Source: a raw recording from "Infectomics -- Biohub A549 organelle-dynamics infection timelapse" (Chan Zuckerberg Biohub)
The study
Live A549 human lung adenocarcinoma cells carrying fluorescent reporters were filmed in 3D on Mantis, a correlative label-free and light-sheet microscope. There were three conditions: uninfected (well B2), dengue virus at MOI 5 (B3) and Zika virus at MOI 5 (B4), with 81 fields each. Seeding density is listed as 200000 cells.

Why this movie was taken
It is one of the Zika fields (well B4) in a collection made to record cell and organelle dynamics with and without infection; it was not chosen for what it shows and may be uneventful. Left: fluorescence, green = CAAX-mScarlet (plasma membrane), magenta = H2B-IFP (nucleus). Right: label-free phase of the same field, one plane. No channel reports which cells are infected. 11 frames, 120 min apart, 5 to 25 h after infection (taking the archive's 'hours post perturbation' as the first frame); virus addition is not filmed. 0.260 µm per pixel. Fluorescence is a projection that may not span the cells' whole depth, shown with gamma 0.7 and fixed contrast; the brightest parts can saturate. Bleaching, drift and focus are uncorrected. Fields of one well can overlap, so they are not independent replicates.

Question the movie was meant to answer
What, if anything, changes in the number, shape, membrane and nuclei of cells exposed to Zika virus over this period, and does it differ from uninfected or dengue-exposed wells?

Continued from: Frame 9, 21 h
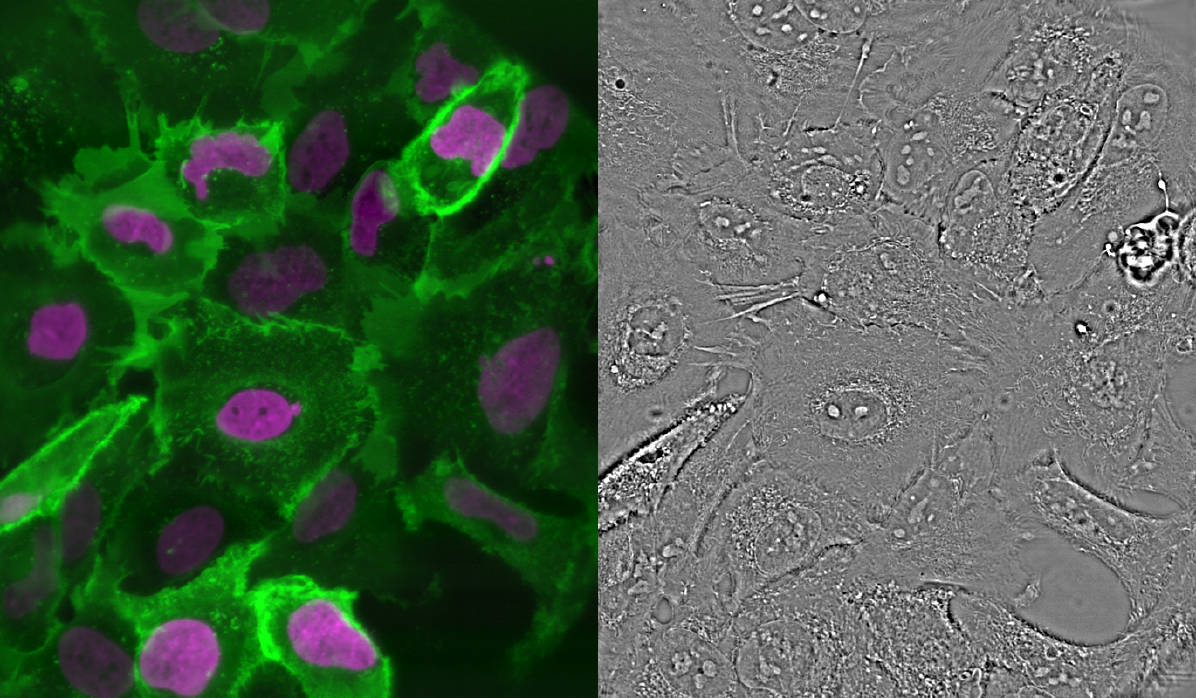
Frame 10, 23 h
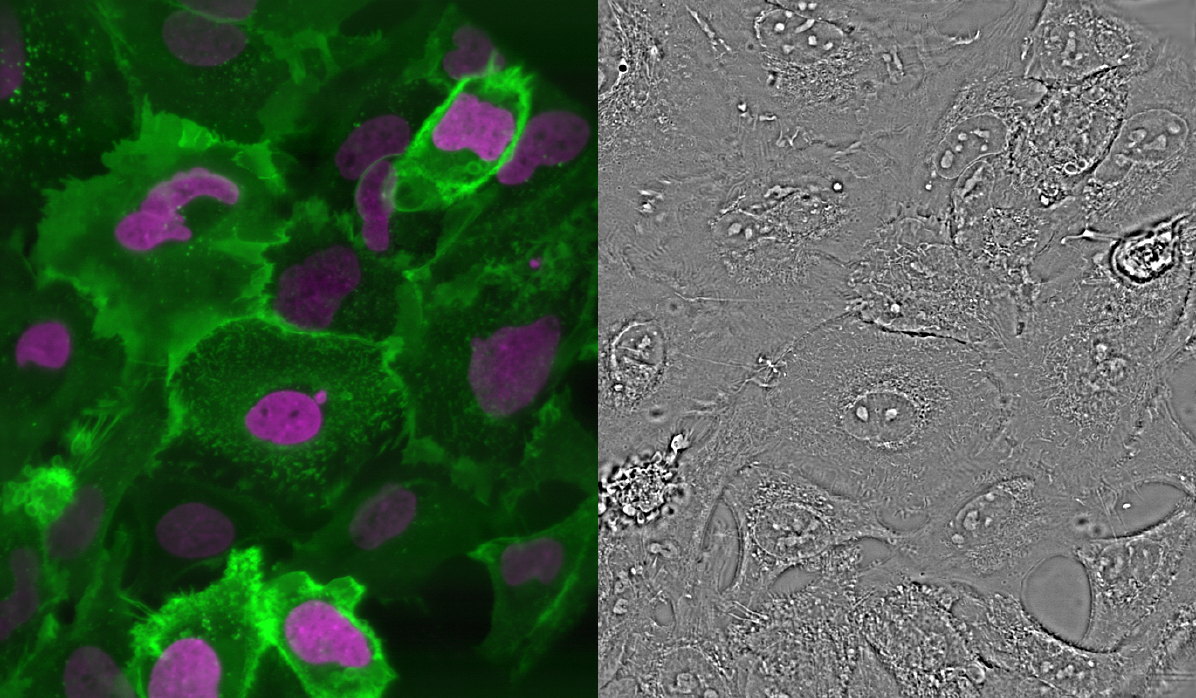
The upper-left sisters now look like a single cell. The membrane borders that separated them at 21 h are gone, and one broad lamella surrounds both nuclei, which touch or overlap around a shared granular zone. A chromatin bridge joined these nuclei at 17 h, so the likeliest explanation is that abscission never completed and the intercellular bridge widened until the two bodies merged; a persistent bridge is a recognised route to a binucleate cell in other work [PMC5192180]. Fusion after full separation, or close overlap in this projection, cannot be excluded. The upper nucleus remains arched, favouring a stable organelle mass there without identifying it as a Zika factory.

This lamella has spread down to the central cell, and the neighbouring gap has closed. The central cell keeps its small H2B body.

At the left edge, the narrow, strongly labelled cell has apparently collapsed into a knobbly, rounded body with retraction fibres. Its bright interphase nucleus was visible at 21 h, but only a trace of H2B signal remains here. Condensed mitotic chromosomes should be bright, so death is likelier than mitotic rounding, unless the chromatin lies beyond the edge of the field or outside the imaged depth.

Near the upper right, a curved nucleus wraps around a rounded CAAX-lined lobe of the bright neighbour, suggesting that neighbour pressure can also bend nuclei.

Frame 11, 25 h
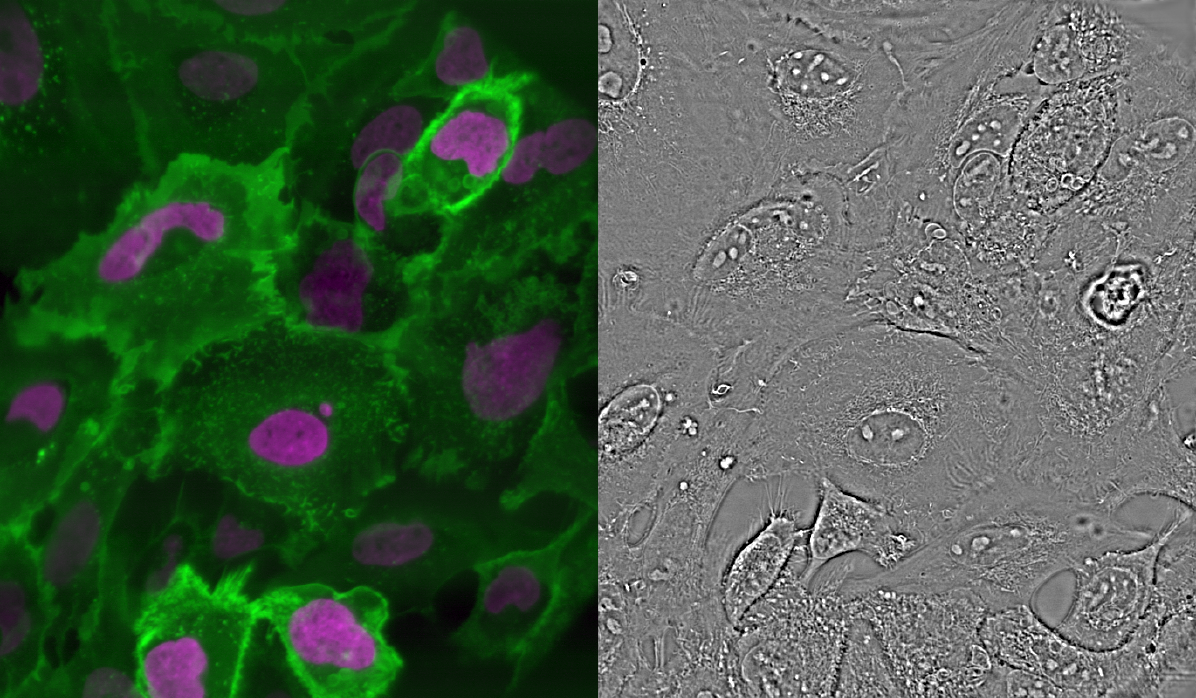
The cell just below the central one has divided. Its single oval nucleus has been replaced by two smaller, dim nuclei, each in a compact, phase-dense body fringed with fibres. One is compact; the other is smaller and dumbbell-shaped, so the chromatin may still be reshaping or may have been shared unevenly. Low H2B signal in both fits one dim parent, and the gap opened beside them suggests they have not fully respread. If tracked correctly, the parent is the cell that blebbed at 5 and 9 h, so its early blebbing did not prevent a later mitosis. Cells here still divide 25 h after exposure, although this one's infection status is unknown.

The knobbly cell at the left edge is gone, leaving scattered small rounded bodies, one with a trace of H2B. With no daughters in its place, death with detachment is likely, though part of it could have left the field.

The central cell's small H2B body now stands clear of the nucleus with no visible link. Since 5 h it has travelled about halfway around the nuclear edge, so it is probably a micronucleus. The cell has also lost many short membrane ridges.

The upper-left nuclei still form one arch within a shared lamella, supporting a binucleate cell. Overall, division continues alongside limited loss, and neither can be attributed to Zika.

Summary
A549 cells move and join by coupling actin-driven lamellipodia to adhesion and myosin contraction; CAAX follows their membrane and H2B their chromatin. From 5 to 13 h, scattered cells crawled and spread into a loose sheet whose gaps repeatedly opened and resealed. One narrow cell, if tracked correctly between frames, alternated between blebbing and smooth or ruffled margins, travelled past the central cell, joined the sheet and then divided between 23 and 25 h, so its blebbing was not terminal. A telophase pair is clear at 15 h. The upper-middle cell probably divided by then too, its daughters staying tethered by a beaded strand to 19 h. The upper-left pair was joined at 17 h by a chromatin bridge and by 23 h shared one lamella, so its cytokinesis probably failed. One cell collapsed by 17 h, probably by apoptosis; another lost most of its H2B signal and rounded at 23 h, probably dying. Some nuclei bent, several reversibly. By 25 h the cells formed a more crowded, still dividing layer.

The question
The movie answers this partly. Visible nuclei rise from about ten at 5 h to about 23 from 19 h on, through both immigration and at least three, probably four, divisions. Cells spread and join (5, 11 and 15 h), while membrane ruffles and blebs come and go. Nuclei become more varied, with bends (9, 13 and 21 h) and one nucleus nearly doubling in outline, and one or two cells are probably lost (17 and 23–25 h). There is no widespread death by 25 h. Control fields show the same range: two uninfected fields rise from roughly 24 to 34 and 15 to 26 nuclei, a dengue field stays near 25, and another Zika field rises from about 13 to 27. Uninfected cells also carry lobed, budded and paired nuclei, and one divided with scattered chromatin fragments at 21 h. So nothing here is clearly specific to Zika, but one to two fields per well, unequal starting density and no infection marker leave a modest effect undetectable.

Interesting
1. The central cell's H2B body is present from 5 h, travels about halfway around the nucleus relative to its nucleoli, and stands clear of it at 25 h. That favours a micronucleus present before filming over a bud formed during it, though interphase budding on a stalk is known elsewhere [PMC3206950]. The right-hand nucleus has a bud that stays in place, a useful contrast. Full 3D stacks, lamin B1 and DNA-damage staining would test this.

2. The upper-left sisters keep an H2B thread between them at 17 h, look separate at 19–21 h, and share one cell from 23 h. I am fairly sure of the bridge, moderately sure of the merging, and less sure one caused the other. Faster imaging with a midbody marker, and cytoplasmic photoactivation in one half, would test it. Bridge and binucleation rates should be compared across wells, because uninfected cells also mis-segregate chromatin.

3. Nuclei curve around a granular zone (upper left, 21 h) or a CAAX-lined lobe of a bright neighbour (upper right, 23–25 h). In other work about 80% of Zika-infected A549 cells gather replication vesicles on one side of the nucleus by 24 h [PMC13288479], so the zone is worth testing, yet bent nuclei also occur uninfected. Organelle clusters, neighbour pressure or early cell engulfment are alternatives. Staining dsRNA, NS protein, ER and Golgi, plus 3D membrane views, would separate them.

